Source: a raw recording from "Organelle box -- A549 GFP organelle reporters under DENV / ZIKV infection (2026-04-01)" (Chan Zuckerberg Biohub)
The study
Live A549 human lung adenocarcinoma cells, each well carrying one GFP-tagged organelle marker (SEC61B, TOMM20, EEA1 or CLTA), were filmed in 3D on a spinning-disk confocal, uninfected or after adding Dengue or Zika virus.

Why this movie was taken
It is one of many fields in a systematic collection, not chosen for what it shows; with this marker there are 17 Zika, 18 Dengue and 18 uninfected fields, from two wells each. This one is Zika, well A6. Left: GFP-SEC61B, marking endoplasmic reticulum, a maximum projection that may not span the whole cell depth (gamma 0.7, fixed contrast; the brightest parts can saturate). Right: label-free phase of the same field, one plane, reconstructed from brightfield. Scale 0.352 µm per pixel. Only 4 frames, at 0, 6, 12 and 18 h after the first; filming began a few hours after virus was added, and the exact delay and dose are not given. No channel reports which cells are infected. Cells can move, divide or detach unseen between frames. Bleaching, drift and focus are not corrected. Fields of one well may overlap and are not independent replicates.

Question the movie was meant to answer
Do the endoplasmic reticulum marker's distribution and brightness, or the cells' shape and number, change over 18 h in a Zika-exposed well, and how does this compare with uninfected and Dengue fields?

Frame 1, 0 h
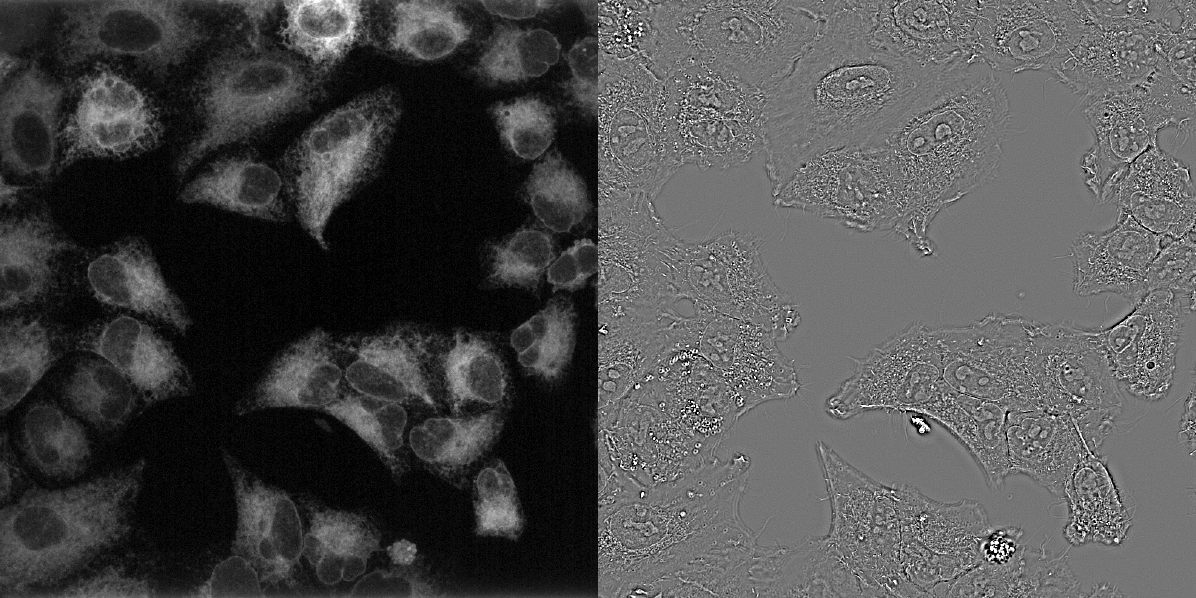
These A549 lung epithelial cells carry GFP on SEC61B, a tail-anchored subunit of the Sec61 channel that passes new proteins into or across the ER membrane, so the signal maps one continuous membrane system from nuclear envelope to cell edge. Zika depends on that system: in other work, its polyprotein is made at the ER, its genome is copied in invaginated ER membranes, and new particles bud into the lumen. Infection can gather ER beside the nucleus and, in some cells, cause vacuolation and death. The experiment asks whether such remodelling appears over 18 h.

For now the ER looks largely intact. SEC61B outlines the nuclei, is dense beside them, often on one side, and loosens into a fine network toward the thin margins. The cells form spread, attached islands around open substrate, with tapered tips suggesting motility, and nucleoli are clear in phase. Marker level varies between cells, probably from uneven expression and thickness. Two bright cells near the top have coarser ER. In the upper-left one, the two large marker-poor areas hold nucleoli in phase, so it is probably binucleate; smaller round spaces at their edge could be nuclear lobes, vacuoles or droplets. Several other nuclei are lobed. One rounded, granular body beside the bottom group is probably a dying cell or its remains. Because filming began hours after virus addition, this is not a pre-infection baseline, and none of these features identifies an infected cell.

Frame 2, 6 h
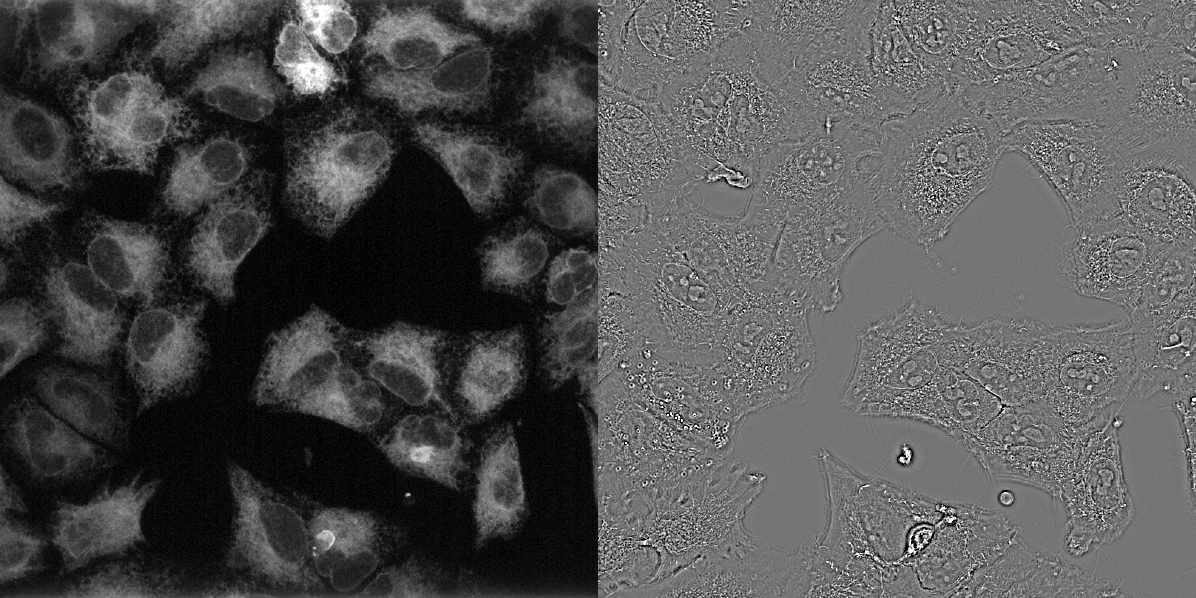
Over six hours most of these cells spread and move rather than fail. The upper group meets the left-hand sheet, its cells broaden, and the open substrate between them narrows. Crawling probably explains most of this, with some division: at the top edge, one bright cell has become an abutting pair of similarly bright cells. They are probably daughters sharing the parent's high marker level, although a neighbour could have moved in from outside the view. Most cells still have SEC61B-lined nuclei, dense ER beside them and a fine peripheral network, so there is no field-wide ER collapse.

The clearest new ER change is in one cell of the lower island, which now holds a compact, very bright SEC61B patch of about 40 µm² against its lobed nucleus, with no matching refractile body in phase. Membrane gathered around viral replication sites would fit: in Zika-infected HeLa cells, perinuclear ER clusters carry viral proteins and double-stranded RNA (PMC10754076). Stacked ER caused by excess tagged protein remains possible. In the cell group below, a bright crescent coincides with a refractile body, so it is more likely dying or engulfed material. The rounded body seen nearby earlier is gone from its place and may be its source. The coarse-ER cell at upper left has flattened by about a third without losing brightness, and its two nuclear outlines are now distinct, so it is a spreading, probably binucleate cell rather than a vacuolating one.

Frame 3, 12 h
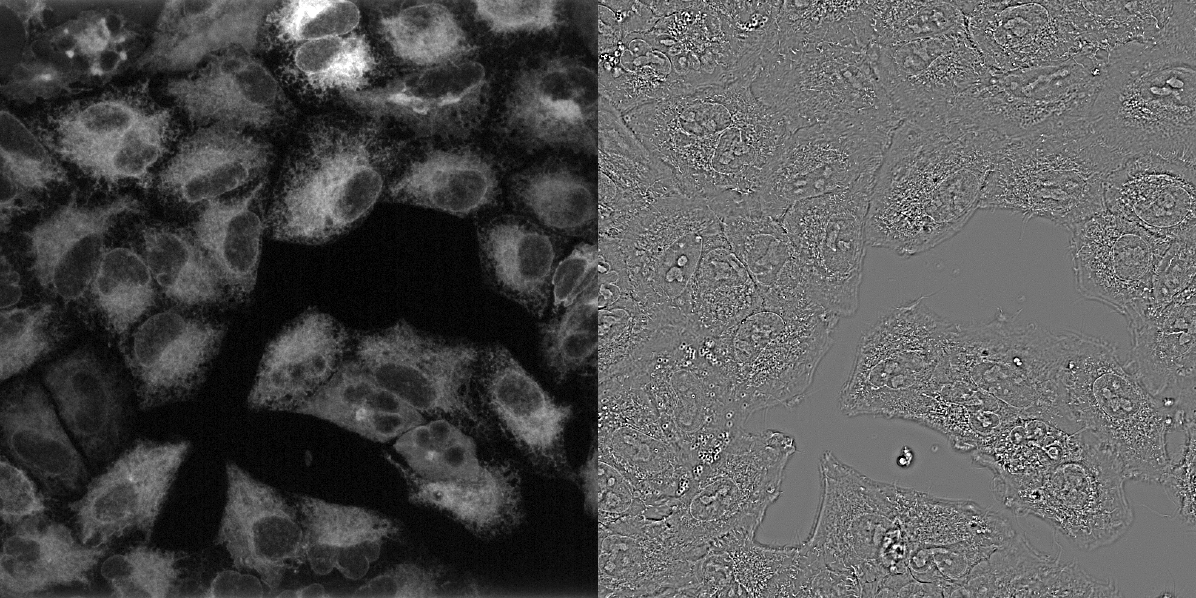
The sheet keeps spreading while ER remodelling reaches more individual cells. Most cells still have a SEC61B-lined nucleus, dense ER beside it and a fine peripheral network. A small gap within the left-hand sheet has closed, and the channel beside the lower island has narrowed, so most cells remain attached and motile.

In the lower island, the probable successor of the cell with the compact patch and its adjoining neighbour have both lost the reticular look: SEC61B is now smooth through the cytoplasm, with one small bright spot in each. Most of their round, marker-poor spaces have sharp rims and nucleolus-like bodies in phase, so they are probably lobes of fragmented nuclei rather than vacuoles. A cell at upper left has bright ER clumps among similar dark spaces, some also nuclear lobes, and a smaller cell beside it has a bright spot. Two at upper right have dense ER strands or a broad patch pressed into the nucleus. Such perinuclear gathering fits flavivirus replication compartments, and similar patches are rare at this time in two uninfected fields with the same tag, which weakens tagged-protein excess as the only cause. Nothing here shows that these cells are infected.

In the bottom group, the bright crescent has gone while a refractile remnant persists, consistent with debris being degraded or shed.

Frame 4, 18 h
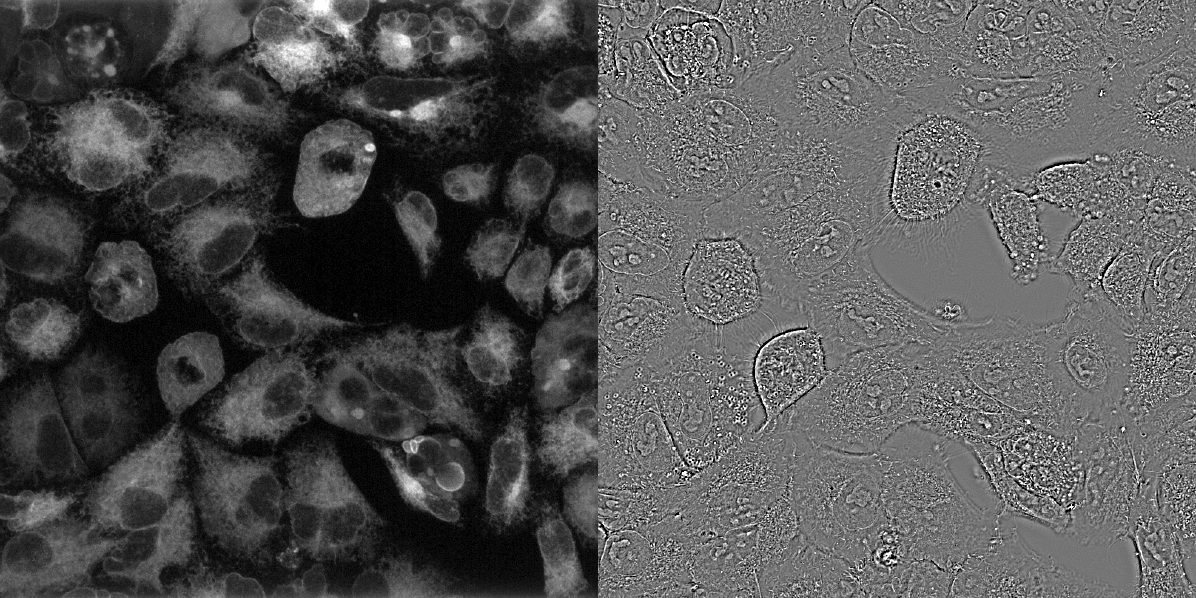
Division and ER condensation now run side by side. Three cells in the upper middle and left have compact, sharp-edged bodies, and at least two keep fine retraction fibres, so the cortex contracted while some adhesions held. SEC61B fills these bodies almost evenly around irregular dark centres, with no clear nuclear rim in either channel. Mitosis is the best reading, with ER pushed out of the chromosome and spindle region; uninfected fields contain cells like these. Early death is less likely, but no chromosome label settles it. Along the right of the central gap, about three broad cells have been replaced by about six smaller ones, some paired, each with its own nucleus, which suggests recent divisions, though some may have crawled in or pulled back. Other cells extended and joined the lower island to the sheets beside and below it.

Compact juxtanuclear ER has become more common. Two adjoining cells at the top each hold a bright patch ringed by petal-like nuclear lobes, and the upper-right patches are now denser, the largest about 75 µm². A smooth cell at the right edge has bright inclusions. In the lower island, one smooth cell's ER is now severely disorganised: bright SEC61B rims surround a sphere about 10 µm wide and several small bodies in dim cytoplasm, probably swollen or wrapped ER. Its neighbour stays smooth, with bright inclusions. These changes fit flavivirus remodelling but do not prove it. Most cells keep nuclear rims and networks, so the change is patchy.

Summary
In these A549 cells, SEC61B traces the ER, which is continuous with the nuclear envelope and is the membrane Zika is known to remodel for replication. At 0 h most cells have clear nuclear rims, dense ER beside the nucleus and a fine peripheral network. The islands then spread and join through crawling and probably division, while the network survives in most cells.

ER change begins locally and recurs in more cells. One lower-island cell holds a compact bright patch at 6 h. By 12 h it and its neighbour have smooth ER around nuclear lobes, and by 18 h one contains bright-rimmed spheres. Cells at upper left and upper right gather bright ER by 12 h, and a pair at the top shows patches ringed by nuclear lobes at 18 h.

At 18 h three compact cells are probably mitotic, and small, paired cells along the central gap suggest recent divisions.

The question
SEC61B distribution changes in a minority of cells, increasingly with time. Compact bright ER patches, found by one contrast threshold that also catches some debris and edges, numbered 2, 3, 8 and 17 at 0, 6, 12 and 18 h. Two uninfected fields ended with 2 and 5, another Zika well with 16, and two Dengue fields with 30 and 36. Patches therefore rise clearly above these controls in both Zika fields, and more strongly and widely with Dengue. This supports a virus-associated effect, but a few fields, with no infection labels, cannot test it or assign any one cell to Zika.

Brightness does not separate the conditions: median signal over cells rose about 12% here and 12–17% in the uninfected fields. Cell spread and number do not either: marker-free area fell from 38% to 14% here, while gaps also closed in uninfected and Dengue fields. More cells occupy the view late, with no widespread loss; migration and division cannot be fully separated. Compact cells resembling mitosis and lobed nuclei also occur without virus.

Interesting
1. ER condenses beside nuclei that fold around it, most clearly in the top pair at 18 h. In Zika-infected HeLa cells, perinuclear ER clusters carry viral proteins and double-stranded RNA and become common from about 16 h after infection (PMC10754076), so replication compartments are plausible here. My confidence is good that patches increase, moderate that virus is the cause. Staining the same cells for viral protein and double-stranded RNA would test it.

2. Two adjoining lower-island cells lose reticular SEC61B texture by 12 h, and by 18 h one has bright-rimmed spheres. Local viral spread, shared lineage or tagged-protein stress could explain this. Smooth SEC61B also occurs in late Dengue cells but in a few uninfected cells too, so smoothness alone is not diagnostic. Faster imaging, then electron microscopy of the same cells, would show whether the spheres are swollen or wrapped ER.

3. Several nuclei are lobed or multiple already at 0 h, including a probably binucleate cell at upper left and one in the bottom group that seems to persist to 18 h. Uninfected fields have them as well, so earlier faulty division or polyploidy in this line is plausible. Later lobing around ER patches may be a separate effect. DNA and lamin staining in 3D, scored with and without patches, would separate the two.

